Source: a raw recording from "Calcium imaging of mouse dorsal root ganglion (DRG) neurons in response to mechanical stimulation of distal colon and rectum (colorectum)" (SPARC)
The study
The authors image DRG still connected to the colorectum ex vivo, in 32–34°C Krebs solution, to characterise how colorectal afferents respond to mechanical and chemical stimuli and where these neurons lie across thoracolumbar and lumbosacral ganglia.

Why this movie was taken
It is one of many recordings, made ganglion by ganglion and stimulus by stimulus, not chosen for what it shows. It films the L5 DRG of a female mouse (20200609, 19.7 weeks, zymosan group). VGLUT2 sensory neurons express GCaMP6f (brighter when calcium rises); only a small share of a ganglion's neurons serve the colon. The stimulus, inferred from the file name, is probably graded colorectal distension (15 to 60 mmHg steps); onset times are not recorded. Widefield; 175 frames, one kept in 12 of 2100, over about 35 s (estimated from this mouse's other recordings), so brief events can be missed. Scale unknown. Top: fluorescence as deposited, reduced in size. Bottom: same field, aligned, each spot's rise over baseline relative to its surroundings (black none, white 4%), lightly smoothed; it hides field-wide changes, and focus shifts, movement, debris or dust can light it up.

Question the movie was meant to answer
Do any neurons in this ganglion change their calcium signal during the stimulus, and if so where and when?

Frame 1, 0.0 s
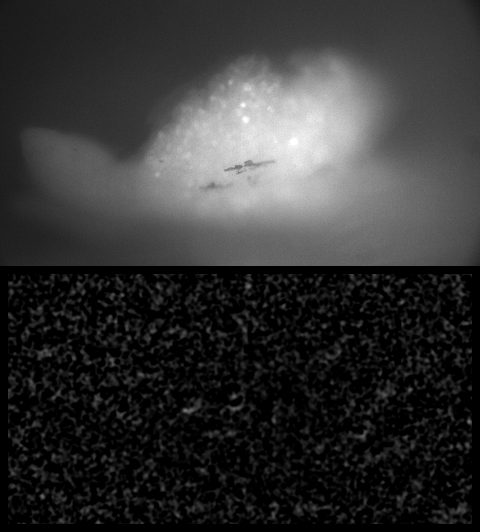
The L5 dorsal root ganglion houses the cell bodies of sensory neurons whose axons split, one branch reaching peripheral tissue and the other the spinal cord. A colonic afferent's endings in the gut wall turn stretch into depolarisation and, if threshold is reached, spikes. As spikes invade the soma, voltage-gated channels admit calcium, which GCaMP6f in these VGLUT2 neurons reports as brightening; the signal decays over a second or so as calcium is pumped out or sequestered. Distension, probably the stimulus here, would test whether any L5 neurons receive this input. L5 is a main contributor to the mouse sciatic nerve (PMC4007621), and in a similar preparation only 0.9% of 791 recorded colorectal afferents lay in L5, all high-threshold (PMC6513768), so few responders, or none, are expected. Zymosan, used to inflame the colon, could have raised excitability.

For now the ganglion appears to be at rest. Rounded somata crowd its exposed upper flank, while deeper or out-of-focus cells merge into a haze. A few somata stand out, but one image cannot tell whether they hold more indicator, have higher resting calcium or are damaged. The change map shows no convincing soma-shaped rise; a few faint lower-edge arcs within the ganglion stand only slightly above the noise and may reflect slight misalignment or dust. A field-wide rise would be hidden there.

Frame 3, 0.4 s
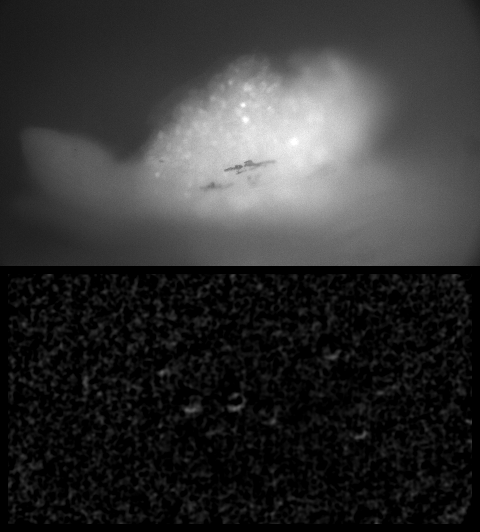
The L5 neurons stay quiet over this interval: no soma shows a convincing calcium rise. The brightest cells and the crowded upper flank look as they did at the start, so those somata probably hold steady calcium, with no detectable burst of spikes invading them. Occasional single spikes could still go unseen, because each admits little calcium and light from out-of-focus neighbours dilutes the GCaMP6f signal.

The faint arcs persist in place, so they are not just noise. However, they are crescents with mostly the same lower-edge bias, and some lie where no soma is resolved, which suits slight displacement or dust better than calcium filling a cell body. A weak spot at the upper flank has only just appeared and is too faint to call a response.

With onset unrecorded, this silence could mean distension has not begun, is below threshold, or does not drive these neurons.

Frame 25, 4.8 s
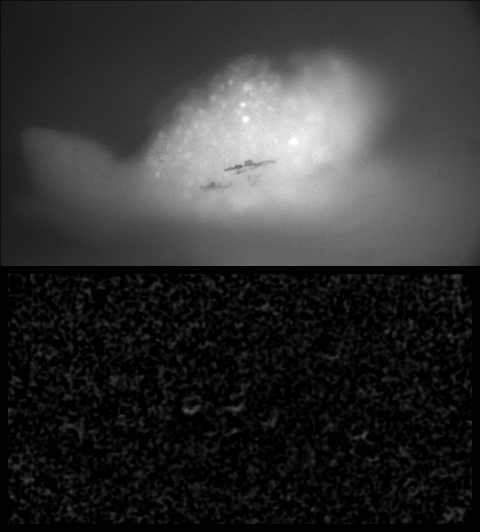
The L5 neurons remain quiet for these further four seconds. None of the resolved somata on the upper flank, nor the few brightest cells, shows a calcium rise that fills the cell body and then decays. A sustained spike train should load a soma with calcium for long enough to span several kept frames, so strong, maintained firing in the in-focus cells is unlikely; sparse spikes or activity in deep cells could still be missed.

The weak spot at the upper flank is gone by about 1.8 s. It never rose clearly above the flicker and lay at the blurred margin, so it does not count as a response. The crescents stay in place until about 4.6 s, unlike calcium transients. At 4.8 s they weaken as the image border makes its first move while the somata keep their places. The images appear to be already registered to the tissue, so this means the ganglion has just begun to move under the camera. A faint new arc lies in the separate lobe beside the ganglion, where no somata are resolved.

In other work, uninjured DRG neurons are mostly silent without input. Any zymosan sensitisation here has produced no obvious ongoing firing.

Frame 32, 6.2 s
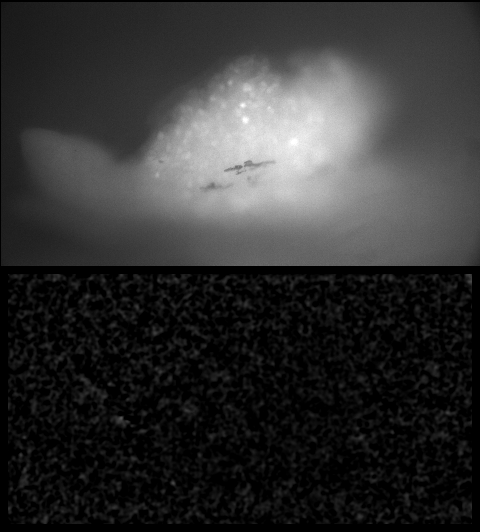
The L5 neurons remain quiet, and what changes is the ganglion's position rather than its calcium. No soma on the upper flank brightens as a filled disc, and the brightest cells look the same, so there is still no sign of a spike train invading an in-focus cell body.

The movement that began at 4.8 s carries the ganglion by about a third of a bright soma's width by 6.2 s, judged from the image border. The standing crescents fade together as it moves and are gone by about 5.6 s, including the one in the neighbouring lobe where no somata are resolved. Unrelated neurons would rarely clear calcium in such unison; fixed dust sliding relative to the tissue would do exactly this. From about 5.8 s, a ragged patch grows at the notch between lobe and ganglion, with a faint smear just outside the lobe's margin, and the lobe shifts slightly against the ganglion at about this time. Tissue edges are the likeliest places for such flexing to mimic a rise.

The attached colon may be pulling on the ganglion as it fills or contracts, or perfusion may be moving it. That is a guess, and does not establish that distension has begun.

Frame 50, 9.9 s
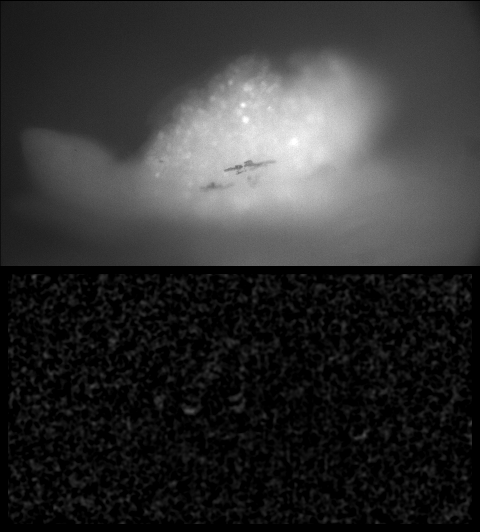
The L5 neurons stay silent while the ganglion probably holds its new position and then moves part of the way back. No soma on the upper flank fills with signal, and the brightest cells hold steady, so no in-focus neuron shows the calcium load of a sustained spike train.

The patch at the notch is gone by 6.8 s, and the map stays at flicker level until 9.3 s. The tissue is steady but not back at rest: the image border keeps its full offset throughout. At 9.5 to 9.7 s the offset halves, and by 9.9 s several faint crescents appear together, some in the mid-ganglion and one near its far lower margin. They mark the same places and lower rims as at the start, as fixed dust would when the ganglion returns toward where it began. Colonic afferents recruited together by distension could brighten at once, but calcium should not mark matching lower rims.

The displacement lasted about four and a half seconds and ended abruptly. Filling and emptying of the attached colon could do this, but one episode cannot time the distension.

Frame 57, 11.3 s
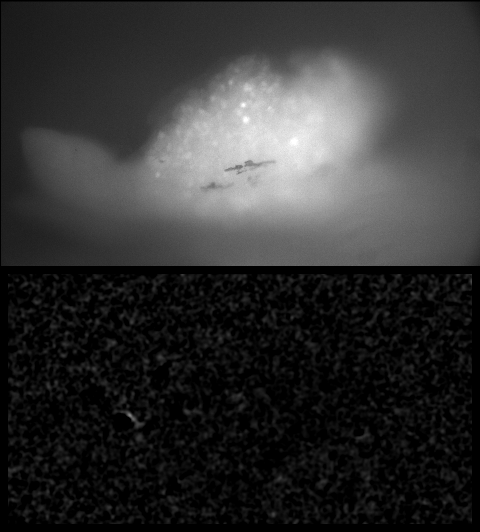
The L5 neurons still show no calcium response, while the ganglion probably begins a second displacement and flexes against the neighbouring lobe. No soma on the upper flank fills with signal, and the brightest cells hold steady, so there is no sign that distension, if under way, is driving sustained firing in the in-focus cells.

The mid-ganglion crescents last about a second, then weaken by 11.3 s without filling a cell body, just as the image border starts to move away again. As they weaken, a thin arc that emerged at the notch by 10.9 s strengthens, with a patch of no rise beside it on the lobe side. That pairing suits a displaced tissue edge better than a neuron loading with calcium, and no soma is resolved there.

The same sequence, crescents fading and then the notch lighting up, accompanied the first displacement at about 5 to 6 s. The repeat strengthens the movement reading, though two episodes cannot establish a rhythm or show whether the colon, rather than perfusion, is the source.

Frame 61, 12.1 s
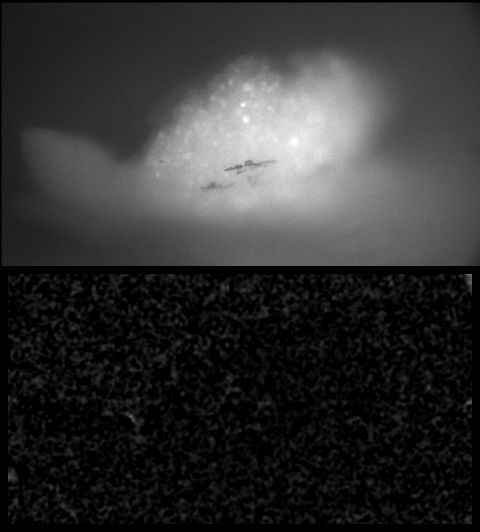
The L5 neurons still show no calcium response; the ganglion reaches its second displaced position, and the tissue at the notch probably relaxes there rather than returning. The image border stops moving by about 11.9 s, slightly farther out than in the first displacement. The arc at the notch peaks around 11.5 s, then fades to a trace by 12.1 s. GCaMP6f can decay at about this pace, so timing alone would not exclude a neuron. However, the adjoining patch of no rise shrinks along with the arc, as expected if lobe and ganglion briefly move against each other and then settle; a soma clearing calcium would simply dim.

A faint spot on the blurred margin of the upper flank appears most clearly at 11.5 s and is lost in the flicker by 12.1 s. It does not become a distinct filled soma, so it is too weak to count as a response. The resolved somata and brightest cells stay steady, with no sign of sustained firing. If this displacement comes from the colon filling, it is not visibly engaging these cells.

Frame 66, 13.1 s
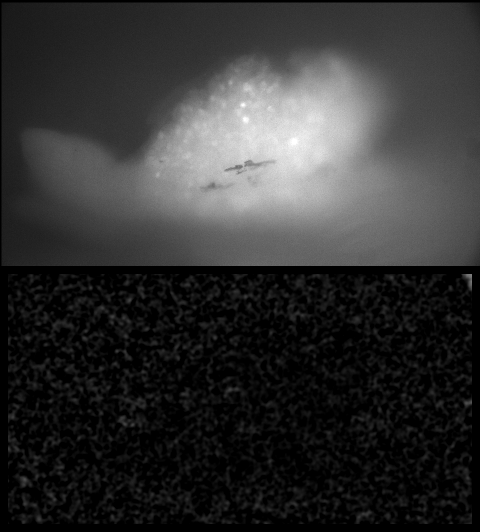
The L5 neurons stay at rest while the ganglion holds its second displaced position and the tissue at the notch settles. The image border hardly moves. The arc is lost by 12.3 s, leaving only a diffuse, barely raised area with a weak clump at 12.9 to 13.1 s. That clump has no soma outline and lies where the tissue has repeatedly flexed, so movement remains likelier than calcium entry.

A very faint mark in the mid-ganglion, near the brightest somata, recurs in roughly the same place throughout this second. Its persistence makes pure noise unlikely, but it neither fills a cell body nor grows. It lies on the upper rim of a site whose lower rim carried one of the earlier crescents, so the same speck of dust, now offset the other way, explains it better than a weakly active neuron.

No other soma brightens. The calmer tissue makes a strong in-focus response harder to miss, yet none appears, so any distension under way is not visibly recruiting these cells.

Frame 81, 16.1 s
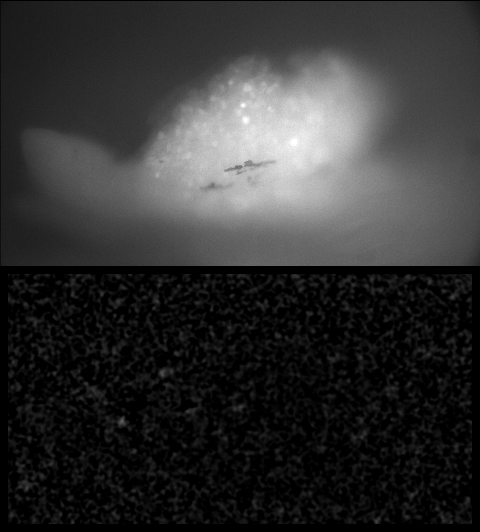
The L5 neurons remain without a convincing calcium response, while the ganglion holds its displaced position and then springs back. The image border keeps its offset until 15.9 s and drops sharply at 16.1 s, ending a displacement of nearly five seconds, similar in length to the first. No soma on the upper flank fills with signal and the brightest cells hold steady, so if the colon was filled during this hold, it did not visibly drive sustained firing in the in-focus neurons.

The faint mid-ganglion mark forms a thin crescent by 13.7 s, lasts until about 14.5 s and is weak by 15.1 s. It marks the upper rim, opposite to the crescents seen near the starting position, as the same dust would with the tissue displaced.

At 14.5 s, weak spots appear at the notch and on the blurred upper margin. Both fade by 15.1 s; the notch spot returns at 15.7 s, and both are present at 16.1 s with a smear just outside the neighbouring lobe. Two neurons sharing an input could brighten together, but these spots follow tissue edges, and the smear lies where no somata are resolved.

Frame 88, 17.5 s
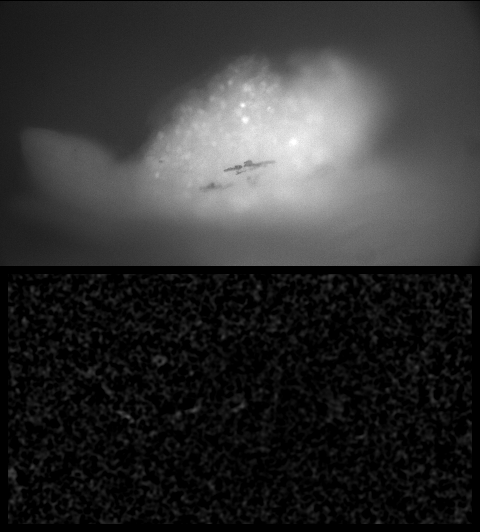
The L5 neurons still give no convincing calcium response, and the ganglion stays near its starting position after springing back. The image border hardly moves from 16.3 to 17.5 s. The resolved upper-flank somata and brightest cells hold steady.

The margin spot fades by 16.5 s without growing, which weakens the case for an active, blurred cell. Lower-rim crescents strengthen in the mid-ganglion and near its far lower margin, as they did after the first return, which fits fixed dust and a tissue that has come back. By 17.3 s the notch arc returns, probably as the lobe flexes against the ganglion.

Two new marks deserve watching. A tiny ring appears on the blurred upper margin at 17.3 to 17.5 s. GCaMP6f is largely kept out of the nucleus, so an active soma can look like a ring, but a sharp ring where cells are blurred more likely marks a particle. In the blurred far flank, a diffuse patch is also just visible at 17.3 to 17.5 s. It is barely above flicker, and only growth and then decay would make it a candidate neuron.

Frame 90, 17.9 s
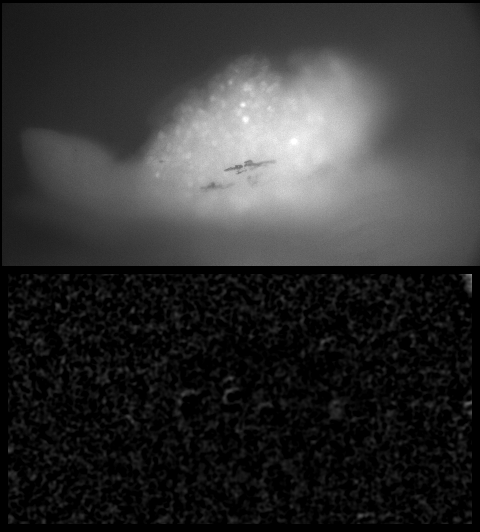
One L5 neuron may be loading with calcium, the first candidate that does not look like a moving edge. In the blurred far flank of the ganglion, away from the resolved somata, the diffuse rounded patch first seen at 17.3 s becomes more compact and slightly stronger by 17.9 s. A filled, soft-edged spot is what an active soma below the focal plane would probably give. It is still only about half a percent above its surroundings, it was already faintly visible before the movement described next, and a focus change could mimic it, so it needs continued growth and then decay.

The ganglion meanwhile begins its third displacement, the largest so far. The image border jumps outward between 17.5 and 17.9 s while the somata keep their places in the registered images, so fixed dust appears to slide across the tissue. The mid-ganglion crescents now mark upper-left rims beside patches of no rise, reversing the lower-rim bias they have near the starting position. The ring on the upper margin is lost by 17.9 s, which argues against a neuron there. The resolved somata remain steady.

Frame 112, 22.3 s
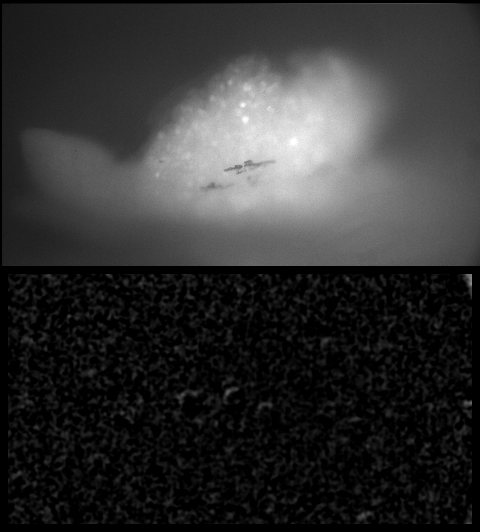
The far-flank L5 candidate rises and fades, but too weakly to confirm as a neuron. Its patch is strongest as a soft disc around 18.3 s, then loses its rounded shape and thins over about two seconds, with only a trace by 22.3 s. A deep soma clearing a small calcium load could do this, and the fade begins while the ganglion is still held. However, the rise began before this displacement, the mark changes shape and creeps as it fades, and a focus change remains possible.

The ganglion stays displaced throughout. The image border holds its offset, edging slightly farther at about 21.1 s, and the mid-ganglion crescents keep their upper-left bias and adjoining patches of no rise, as a held shift relative to fixed dust would produce; neurons would vary independently. Brief spots on the upper margin and at the notch at 18.7 to 20.9 s do not sustain a soma outline. The margin spot also followed the second displacement, so edge movement remains likelier than firing.

The resolved somata hold steady. If the colon is distended during this hold, it has not visibly recruited them, although weak or brief firing could be missed.

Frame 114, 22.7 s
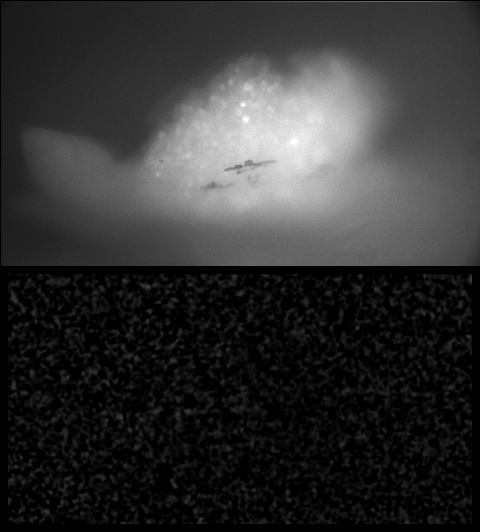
The L5 ganglion springs back toward its starting position for the third time, while its neurons stay quiet. The mid-ganglion crescents, present since about 17.9 s, nearly vanish by 22.5 s, leaving one weak trace that is gone by 22.7 s. Their adjoining patches of no rise fade with them, and the image border's offset shrinks over the same 0.4 s. Separate somata clearing a load held for seconds would be expected to dim over a second or so, each at its own rate. Such a joint, abrupt loss suits the end of a displacement relative to fixed dust.

A pattern now emerges. Three displacements of about 4.6 to 4.8 s, each larger than the last and separated by rests of under two seconds, are hard to explain by random drift. In a similar preparation, the colorectum was distended in ascending 5 s pressure steps (PMC6513768). These movements therefore probably follow the distension itself, transmitted along the attached tissue, although no pressure trace confirms it. On that reading, the resolved upper-flank somata have held steady through three steps.

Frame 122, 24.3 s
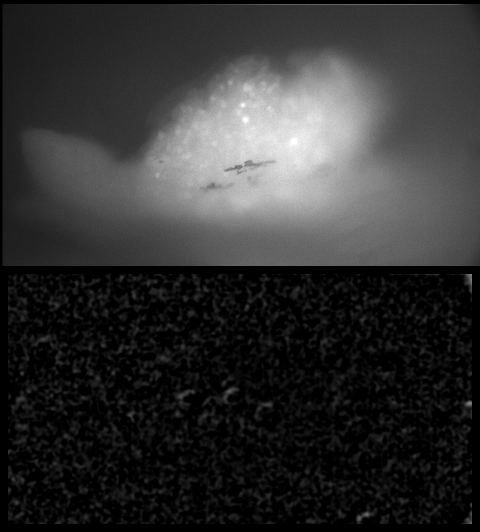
The L5 neurons stay quiet while the ganglion rests briefly and then begins its fourth and largest displacement. Lower-edge crescents return in the mid-ganglion from 22.9 s, are clearest around 23.3 to 23.7 s, and are almost gone by 24.1 s. By 24.3 s they reappear with their upper-left bias, again beside patches of no rise, as the image border jumps outward. Calcium does not jump from one rim of a soma to the other within a fraction of a second, so this reversal strongly favours displacement relative to fixed dust.

The rest lasted about a second and a half, as after the earlier displacements, and the new excursion exceeds the third. That is what a further, higher pressure step in the colon would probably produce, though the pressure itself is not recorded.

A faint spot on the blurred upper margin at 23.3 to 23.5 s is lost by 23.7 s, too weak and brief to count as a response. The resolved somata hold steady as the step begins.

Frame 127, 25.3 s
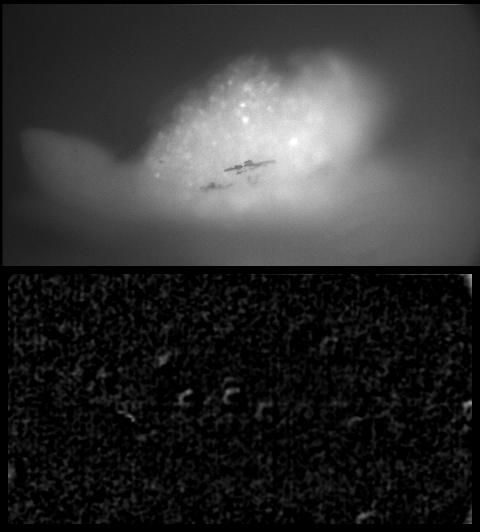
The L5 neurons still give no convincing calcium response, and the ganglion remains displaced, with its edge moving against the neighbouring lobe. The mid-ganglion crescents persist and sharpen with their upper-left bias. The notch arc emerges at 24.5 s, is clearest around 24.9 to 25.1 s and weakens slightly by 25.3 s, again beside a patch of no rise. Neurons sharing an input could brighten together, but not as matching rims, so movement, including dust sliding relative to the tissue, remains the better reading.

A spot on the blurred upper margin is the strongest yet at this site. It is barely visible at 24.3 s, becomes compact by 24.7 s and is about as bright at 25.3 s. A blurred, high-threshold soma slowly loading with calcium as pressure steps up could do this. However, the same site lit soon after the second and third displacements began, and it now grows alongside the notch arc, so an edge flexing at each onset explains it too. Fading with the arc would favour movement; outlasting it would favour a neuron. The resolved somata hold steady, so this probable distension step does not visibly recruit them.

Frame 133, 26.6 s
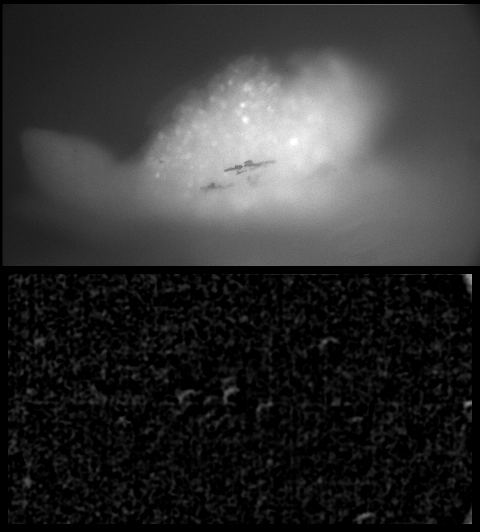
The L5 neurons still give no convincing calcium response, and the ganglion is held in its fourth displaced position while its edges settle. The image border does not move. The upper-margin spot weakens by 25.7 s and is down to traces by 25.9 s. A blurred soma could clear calcium this fast, and the displacement itself does persist. However, the notch arc fades over the same 0.4 s, so edges flexing and then settling could explain both.

The crescents also change together. Their left-sided bias gives way to upper arches by 26.6 s, one passing through a near-ring at about 26.1 s, as a slow creep of the tissue by a small fraction of a cell's width would do over fixed dust. Cytoplasmic calcium around a dark nucleus could make a ring, but it would dim as a whole rather than shift around the rim with its neighbours. Meanwhile, a faint spot lasts from 25.9 to 26.6 s in the bath beyond the lobe, where there are no neurons, so persistence alone cannot identify a cell.

The resolved somata hold steady, with no visible recruitment during this probable distension step.

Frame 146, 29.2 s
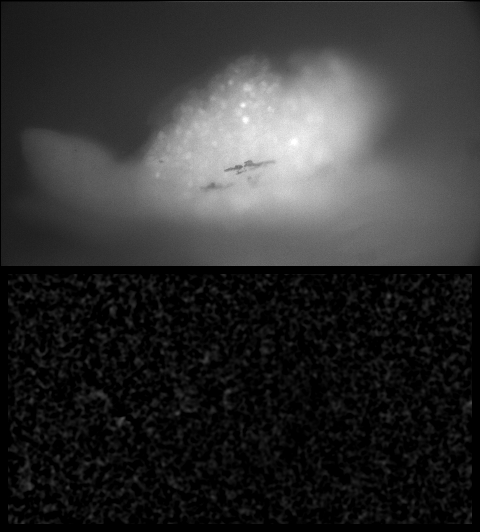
The L5 neurons stay quiet while the ganglion completes its fourth displacement and returns close to its starting position. The image border keeps its offset until 29.0 s, nearly five seconds in all, and jumps back by 29.2 s. The mid-ganglion crescents keep their upper or upper-left rims to the end and then collapse to bare traces. Crescents of the same form on the blurred far flank, and in the dim area below the ganglion where no somata are resolved, are lost with them. Neurons clearing a sustained calcium load would dim at individual rates and would not be matched by marks outside the ganglion, so fixed dust sliding relative to the tissue remains much the better explanation.

Four displacements of similar length and rising size fit a four-step distension, such as the 15 to 60 mmHg series used in a similar preparation (PMC6513768). That is an inference from movement, not a recorded pressure. On this reading, even the highest step ended without visibly recruiting the resolved somata or brightest cells.

The notch shows only an intermittent weak spot, still faintly present at 29.2 s near a vague arc on the lobe side, neither soma-shaped.

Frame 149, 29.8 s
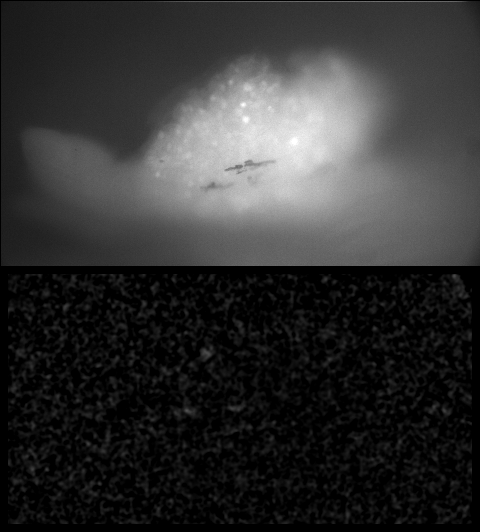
The L5 neurons still give no convincing calcium response, and the ganglion now rests close to its starting position. The notch spot and the vague arc on the lobe are lost by 29.4 s, too abruptly to suggest a neuron clearing calcium. In their place a short, flat streak appears in the mid-ganglion and persists to 29.8 s, when another is visible nearby. Both lie on the lower rims that carried crescents after each earlier return, so fixed dust remains likelier than firing.

A different site on the upper flank now brightens. Several cell widths inside the margin spot seen during the fourth displacement, nearer the resolved somata, a soft patch is faint at 29.2 s and more compact by 29.6 to 29.8 s. It strengthens while the image border is still, so the large displacements do not explain it directly. A slightly blurred soma firing as the colon is released could do this. However, the rise is weak and its centre wanders within this half-second, whereas the somata stay fixed, which also fits a drifting particle or a small focus change.

The resolved somata hold steady.

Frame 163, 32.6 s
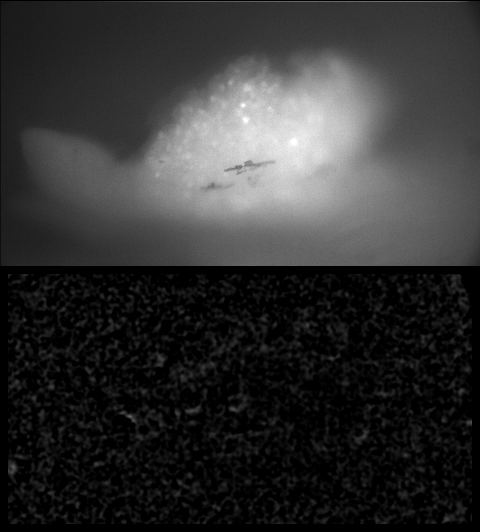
The L5 neurons still give no convincing calcium response, although the newer upper-flank spot is the hardest site to dismiss. It grows to a peak at about 31.0 s, weakens by 31.4 s and spreads into a diffuse trace by 31.8 to 32.2 s. A weakly active, slightly blurred soma could rise and clear calcium this way, and the ganglion is not displaced meanwhile. But the spot's centre moves by more than a cell's width from 29.8 to 32.2 s while the resolved somata stay fixed, as a drifting particle or changing focus would allow and a soma would not. It also merges into a faint, broad brightening along the upper flank, which suits a slight tilt or focus change.

The earlier margin spot flickers again at 31.6 and 32.6 s in its old place, now with no displacement to match.

Lower-edge crescents persist in the mid-ganglion, as expected near the starting position; the one at the far lower margin is clearest at 31.6 to 32.2 s. The notch arc sharpens by 32.6 s although the image border stays still, so the lobe can probably flex on its own. The resolved somata hold steady.

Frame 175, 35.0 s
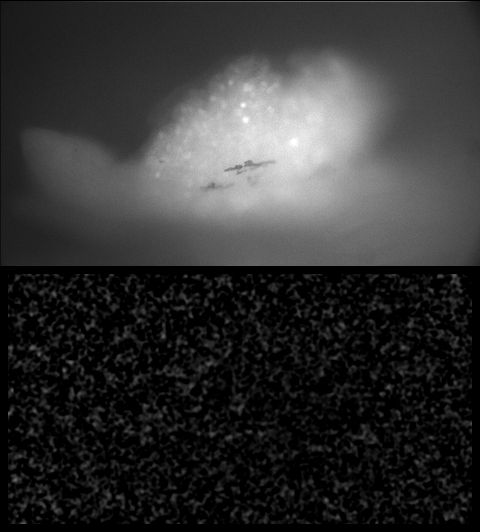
The L5 neurons end the recording without a convincing calcium response, and the ganglion stays near its starting position. The notch arc peaks around 33.0 s, shrinks to a trace by 33.8 s and is gone by 34.2 s, its adjoining patch of no rise fading too, probably as the lobe flexes and settles. The old margin spot is largely lost by 33.4 s. Lower-edge crescents persist in the mid-ganglion until 34.6 s, then vanish by 35.0 s; the last map is noisier throughout, so their loss need not be a biological change.

Across 35 s, about 110 bright cell-like spots on the ganglion each stayed within about 1% of their usual contrast with their surroundings, with no rise and decay separable from movement. The four growing displacements make it likely that distension was delivered, so probably none of these in-focus cells is a colonic afferent strongly driven by it. That fits the rarity of such afferents in L5. Nor is there obvious ongoing firing after zymosan. Deep cells, sparse spikes and the weak spots on the far flank and upper flank remain unresolved.

